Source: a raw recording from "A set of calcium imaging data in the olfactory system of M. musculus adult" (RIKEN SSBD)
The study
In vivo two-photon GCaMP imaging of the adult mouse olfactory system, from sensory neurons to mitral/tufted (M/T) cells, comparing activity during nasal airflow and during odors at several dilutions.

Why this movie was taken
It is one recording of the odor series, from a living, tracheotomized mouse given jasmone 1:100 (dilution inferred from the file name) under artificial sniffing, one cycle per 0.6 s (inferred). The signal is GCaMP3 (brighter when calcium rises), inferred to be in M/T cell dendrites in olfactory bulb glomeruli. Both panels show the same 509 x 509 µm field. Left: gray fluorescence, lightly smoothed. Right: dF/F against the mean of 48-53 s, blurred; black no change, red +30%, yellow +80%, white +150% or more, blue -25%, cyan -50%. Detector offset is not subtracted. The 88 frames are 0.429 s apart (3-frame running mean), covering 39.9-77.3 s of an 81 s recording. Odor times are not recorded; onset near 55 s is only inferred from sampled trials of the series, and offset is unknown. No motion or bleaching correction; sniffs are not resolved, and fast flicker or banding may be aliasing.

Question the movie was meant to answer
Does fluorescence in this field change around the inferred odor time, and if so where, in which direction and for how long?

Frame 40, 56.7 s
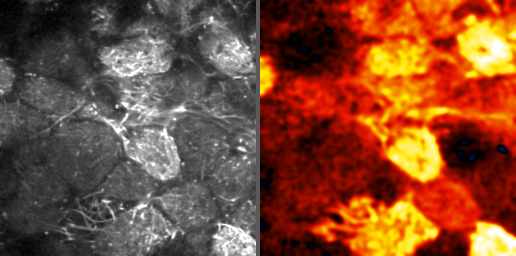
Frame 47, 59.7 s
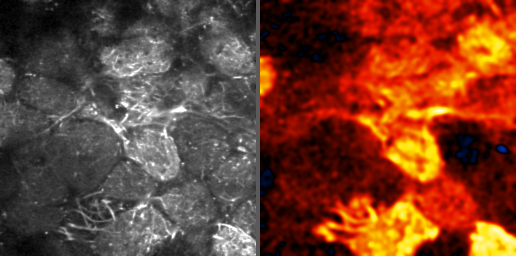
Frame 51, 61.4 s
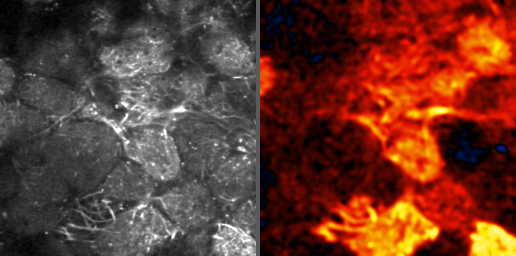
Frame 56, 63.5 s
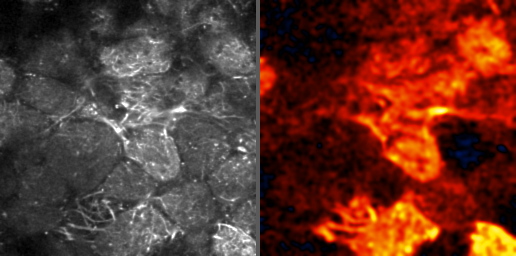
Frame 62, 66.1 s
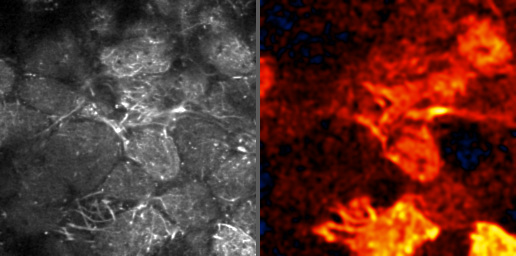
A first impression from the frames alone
A cell-sized profile dips during jasmone and rises when the other responses collapse. Frames: the profile is already below reference at 56.7 s and about 10% low at 58-61 s. It drifts back to reference by about 66 s while its neighbours are still excited, jumps at 68.7 s as the main responders collapse, reaches about +27%, and decays over several seconds. Recovery before offset and excitation after it look like separate steps, so this is not simply release from a constant inhibition. The notes report the same dip and later rise in two other jasmone trials. Established: some juxtaglomerular neurons raise calcium at odor offset [PMC3578271]. Inference: this may be an off cell, inhibited by the odor-driven network and then rebounding. Caveat: a very bright small object is sensitive to a focal shift of a micrometre or less, and a neighbouring band changes with opposite sign.

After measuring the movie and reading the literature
A neuron dips during odor, rebounds after it
In one mouse smelling jasmone, one bright nerve cell beside an unresponsive glomerulus dimmed when its surroundings lit up, crept back towards normal, and then rose well above normal as the odor response ended, in 3 of 3 trials examined.

What could not be tested comes first: no blank, solvent, other-odor or odor-duration trial, inert marker or z-stack was available, so mechanism is inference. What can be counted is one cell, in one field of one mouse, over three of three jasmone trials.

The soma-sized body lies beside a glomerulus that jasmone does not recruit. As the field brightens, the body dims to -18, -11.5 and -20%; as the field falls, it jumps to +29, +41 and +33.5%, with half-rise and half-fall in the same frame each time. Before the fall it is back near reference in two trials and about 13% above it in one, while the field is still +17 to +18%. The observation is confirmed.

It behaves like a neuron. Thin processes on both sides are brighter after offset in all three trials. Lateral drift explains at most 1.4%. Blur strong enough for an 11% dip would cut neighbouring puncta and silent-area contrast to 0.60, whereas contrast during odor stays at 0.94-0.99. None of 42-44 other bright puncta per trial is suppressed below -5%. Frame averaging blurs timing by about 0.4 s but cannot make the sequence.

Several results go against the reading. The processes do not dip during odor, perhaps because of haze. The cell also fluctuates before odor, by up to 19% in one trial and with a 13.5% rise in another, so 'above baseline' depends on the reference window. Fine contrast is 3-6% higher after offset. Movement of this spot alone along the optical axis is not excluded.

The simplest biology is a spontaneously active cell inhibited during odor and rebounding afterwards. In the nearest known paper, odor-inhibited juxtaglomerular neurons were continuously active and four of seven fired above baseline at odor end (PMC3578271). Bursting external tufted cells rebound in slices (PMC6620393). If labeling is confined to mitral/tufted cells, as the record infers, a tufted cell is the better guess than an interneuron.

The first reader's two-step argument is half right. Recovery before offset rules out constant inhibition with constant effect. But field activity halves over the same seconds, so one fading inhibition followed by rebound suffices, and a separate offset input is neither shown nor excluded.

The source paper was not readable, so Figure S4 may show this. Inhibited, rebounding cells are already in print; what remains is recovery during a long odor, in one cell: a modest new example of a known kind.

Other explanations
1. Focal shift (about 12%). For: very bright small object, slow drift partly coincident with recovery, fine contrast up 3-6% after offset. Against: simulated blur large enough for a -11% dip cuts 5 of 6 puncta by 5-11% and silent-area contrast to 0.60, but measured contrast during odor is 0.94-0.99 and the puncta do not dip. In-plane blur is only a stand-in for axial motion; movement confined to this spot is not excluded.
2. Scattered light or normalization (about 3%). The surround is positive during odor, opposite to the dip, and only about +8% or less after offset in the main movie.
3. Separate offset excitation added to inhibition (about 25%). For: signal is near or above reference before the jump. Needs varied odor durations; not run.
4. Airflow or solvent switching (about 10%). Needs blanks; not available.
5. Coincidental spontaneous activity (under 5%). Pre-odor fluctuations are real, but timing repeats in 3 of 3.
6. Inherited from the unrecruited glomerulus. Its mean changes are only -1.8 to +2.9% and correlate negatively with the profile during odor (-0.49 to -0.75); haze makes this weak.

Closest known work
Nearest: PMC3578271 (opened). Same: mouse olfactory bulb, two-photon calcium imaging; 12% of responding juxtaglomerular cells INHIBITED, 3% OFF; 4 of 7 inhibited cells rebounded in spike rate at odor end, variably between trials. Differs: typically 2 s pulses, unselective synthetic dye, rebound reported in spikes. Left as possibly new: recovery during a long (about 12 s, inferred) odor before the rebound, in a genetically labeled cell; n = 1 cell.
PMC6620393 (opened, rebound passages): slices; external tufted cells give rebound bursts after hyperpolarization, vasopressin cells weaker rebound. Candidate mechanism, not odor or in vivo.
PMC4219419 (opened by word search only, no match).
PMC6597857, PMC3610170, PMC8059884 (not opened; abstracts only): M/T and interneuron dynamics; not checked for this pattern.

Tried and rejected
Left panel for peak size: rejected, core clipped. Lateral motion as cause: rejected, effect at most 1.4%. Global blur: rejected by simulation, which would have been seen in contrast and puncta. Inheritance from the unrecruited glomerulus: not supported. Opposite-signed band to the upper right: an odor-excited region (+30 to +39%, then -4 to -7%), not a shifted copy of the profile. An earlier expectation that the processes would share the dip came out negative.
Could processing have produced it? The 3-frame mean smears timing by about 0.4 s and could make the rise look slightly early, but cannot create multi-second recovery or a 22-29% step. The 48-53 s reference sets the zero: in Jasmone_4 the cell was still brighter at 40-44 s, so 'above baseline' is relative to that window. The 4 um blur mixes in surround, which would shrink the dip. The excerpt ends at 77.3 s, so full decay is not seen.

